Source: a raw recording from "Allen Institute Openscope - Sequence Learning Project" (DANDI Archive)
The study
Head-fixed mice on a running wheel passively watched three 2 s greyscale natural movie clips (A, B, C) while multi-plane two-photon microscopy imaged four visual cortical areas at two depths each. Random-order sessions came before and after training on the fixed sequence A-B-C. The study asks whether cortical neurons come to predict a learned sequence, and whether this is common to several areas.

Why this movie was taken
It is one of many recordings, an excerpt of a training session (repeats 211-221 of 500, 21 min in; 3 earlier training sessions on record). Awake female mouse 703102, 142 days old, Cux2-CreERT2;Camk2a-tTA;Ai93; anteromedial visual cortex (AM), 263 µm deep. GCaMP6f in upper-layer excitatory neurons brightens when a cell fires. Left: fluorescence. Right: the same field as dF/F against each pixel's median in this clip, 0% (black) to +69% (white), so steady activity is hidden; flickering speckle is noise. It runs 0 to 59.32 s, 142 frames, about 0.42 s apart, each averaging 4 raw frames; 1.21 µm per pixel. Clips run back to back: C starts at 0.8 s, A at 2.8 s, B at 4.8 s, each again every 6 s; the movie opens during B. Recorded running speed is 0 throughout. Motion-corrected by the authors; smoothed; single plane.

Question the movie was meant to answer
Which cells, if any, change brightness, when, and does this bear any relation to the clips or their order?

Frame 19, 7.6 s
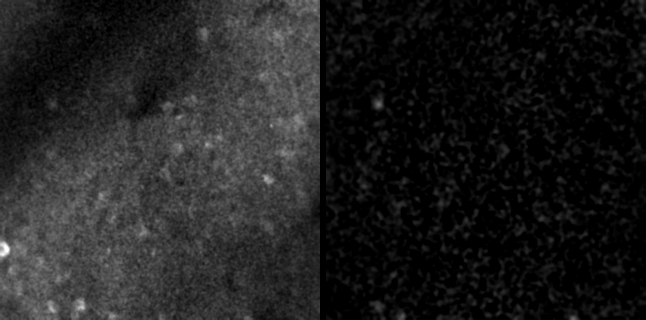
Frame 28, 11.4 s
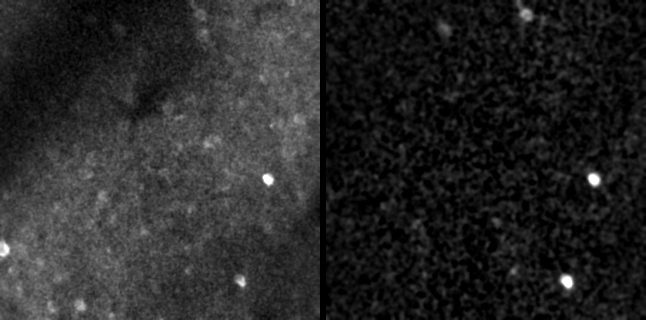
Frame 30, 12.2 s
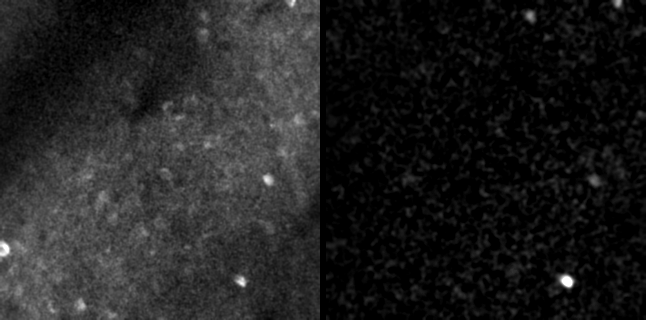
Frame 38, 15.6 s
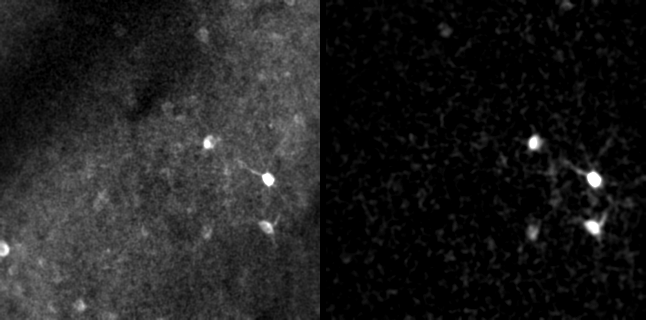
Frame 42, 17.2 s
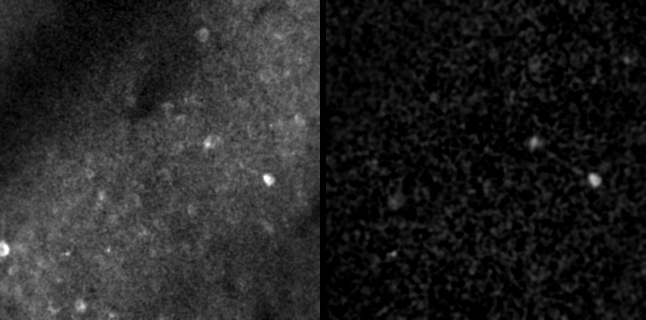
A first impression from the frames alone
Neighbouring neurons with almost the same timing in training may differ in dependence on the sequence. In this movie the leader and its partner look like one ensemble, co-active in nine cycles. The notes report that in the random session the partner fired after every A, including after grey, while the leader did not fire around A. At 45 s the partner also fires without the leader. One cell would then carry plain A information and its neighbour something contextual or labile, within the same small patch of AM. This is inference from one short comparison clip.

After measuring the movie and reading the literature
Neighbouring cells differ; sequence dependence remains untested
Two neighbouring brain cells fire one after the other around the same movie-clip change, and later, in random order, one still answers clip A while the other does not, but a change in image plane, a third overlapping cell and possible tuning to the preceding clip leave learned order dependence untested.

What cannot be tested comes first. The claim needs each cell's A response split by preceding clip, before and after training, in one confirmed focal plane. I have one random clip with seven A presentations, two after C, no pre-training clip and no z-stack. Sequence dependence is therefore untested.

What is seen: the pair is real. Leader and partner, about 38 um apart, are active together in nine of ten main-clip cycles, leader first in nine of nine by a median 0.32 s; the earlier training session gives eight of eight usable cycles. There the partner also fires once with almost no leader signal (A at 2.8 s), and both are silent at 38.8 s.

Two details change. The partner position contains two overlapping somata. The 45 s event belongs mainly to the lower one (11.6-14.3 sd); the upper reaches 3.1 or 4.7 sd depending on template. And no single soma fired after every A in random order: upper 6 of 7, lower 4 to 6 of 7, together 7 of 7. The true partner did answer A after grey, 2 of 2, and after C, 2 of 2.

The leader gave 0 of 7 A responses in random order. Reading this as context dependence is unsafe for two reasons. First, the recording changed: the leader's visibility fell from 0.209 to 0.074, and the upper/lower balance shifted with session-independent templates. I infer a focal shift, but evidence goes against it as a full explanation. In the earlier training session the leader is just as faint (0.069) and fires strongly, and events dimmed to a quarter would still be detected in about half the cycles. Dimming must be roughly fivefold to hide everything. I lowered this from 75% to about 50%.

Second, the leader may not be an A cell. In training it rises late in C, when the partner is flat. In random order its only two soma-shaped events fall at C offsets followed by C and grey; 2 of 2 events, circular-shift p=0.046, post hoc. Yet that is 2 of 10 C offsets, and neither C-to-A transition drove it; a site-level test gave p=0.12.

Processing: projection is the source of the merged partner, since somata at neighbouring depths overlap in a single plane. Averaging four raw frames (0.42 s) blurs onset timing, so firing before A is not established, though the relative order of the two cells is. Excerpting to one minute limits the trial numbers. Display saturation makes peaks lower bounds.

Nearest opened papers: PMC10849505, context-tested sequence cells in V1, and PMC8397750, movie responses with unstable gain. What is left is a description of one pair in one mouse. Ordinary differing stimulus preference, recorded under changed conditions, is the best reading; genuine sequence dependence is about 10%.

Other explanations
1. Leader dimmed by focal-plane change (about 50%, compatible with the above; my first draft gave 75% and was too strong). For: soma visibility falls from 0.209 to 0.074, lowest quiet-image match of 12 somata (0.77; next 0.85); upper/lower balance changes with session-independent templates (0.95/0.21 and 1.00/0.29 in training, 0.34/0.41 in random). Against: in the earlier training session the leader is equally faint (0.069) and matches no better (0.76), yet fires strongly; the random-session leader site is still at the 92nd percentile of local null sites; whole-patch registration is good (r 0.84). Training events dimmed to half would still be detected in 7 of 10 cycles, to a quarter in 5 and 4 of 10, so dimming must reach about one fifth or less to hide A responses. The two C-offset events (0.20-0.25) are about that size relative to the largest training events. No z-stack, so cause untested. 
2. Day-to-day gain change or low reliability (about 25%, overlapping). Upper also fell threefold. The leader misses or is weak in some training cycles. 
3. Genuine sequence dependence or learned anticipation (about 10%). Fits 0/7 versus 6/7, but only 2 of the 7 A followed C, and no pre-training clip was available. 
4. Noise or motion artefact in the training pairing (<3%).

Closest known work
Nearest, opened: PMC10849505 (passages): layer 2/3 V1, four days of ABCD training, cells sorted by selectivity with and without sequence context; little ordinal prediction error; anticipatory-looking ramping already at baseline. Differs: V1, static images, cells not tracked across days, neighbour pairs not discussed in the passages read. 
PMC8397750, opened (passages): V1 responses to natural movies are time-precise episodes, unstable in gain across weeks, with cells overlapping in time but changing gain differently. Same: one of two co-timed cells can fade later. Differs: V1, no order manipulation. 
PMC8397766, opened, one passage: movie responses drift across sessions. 
Not opened, abstracts only: PMC4974656 (weak clustering within salt-and-pepper tuning); PMC8815790 (false transients from neighbouring cells); PMC13496207 (ramping from intrinsic timing rather than prediction). 
Left as new: only the description of this one pair in AM.

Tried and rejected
Single ROI for the partner: rejected, merges two somata. Data-derived upper and lower templates came from different sessions and could bias the balance; repeated with session-independent Gaussians, conclusion kept but lower counts fell from 6/7 to 4/7. Loss of ring as proof of defocus: rejected by the earlier training session, where the leader is equally faint but active. Leader-site signals at 34.5-34.9 and 40.0 s: dendrite. Up to 75-120 left-panel pixels near the pair saturate in a frame, so peaks are lower bounds.

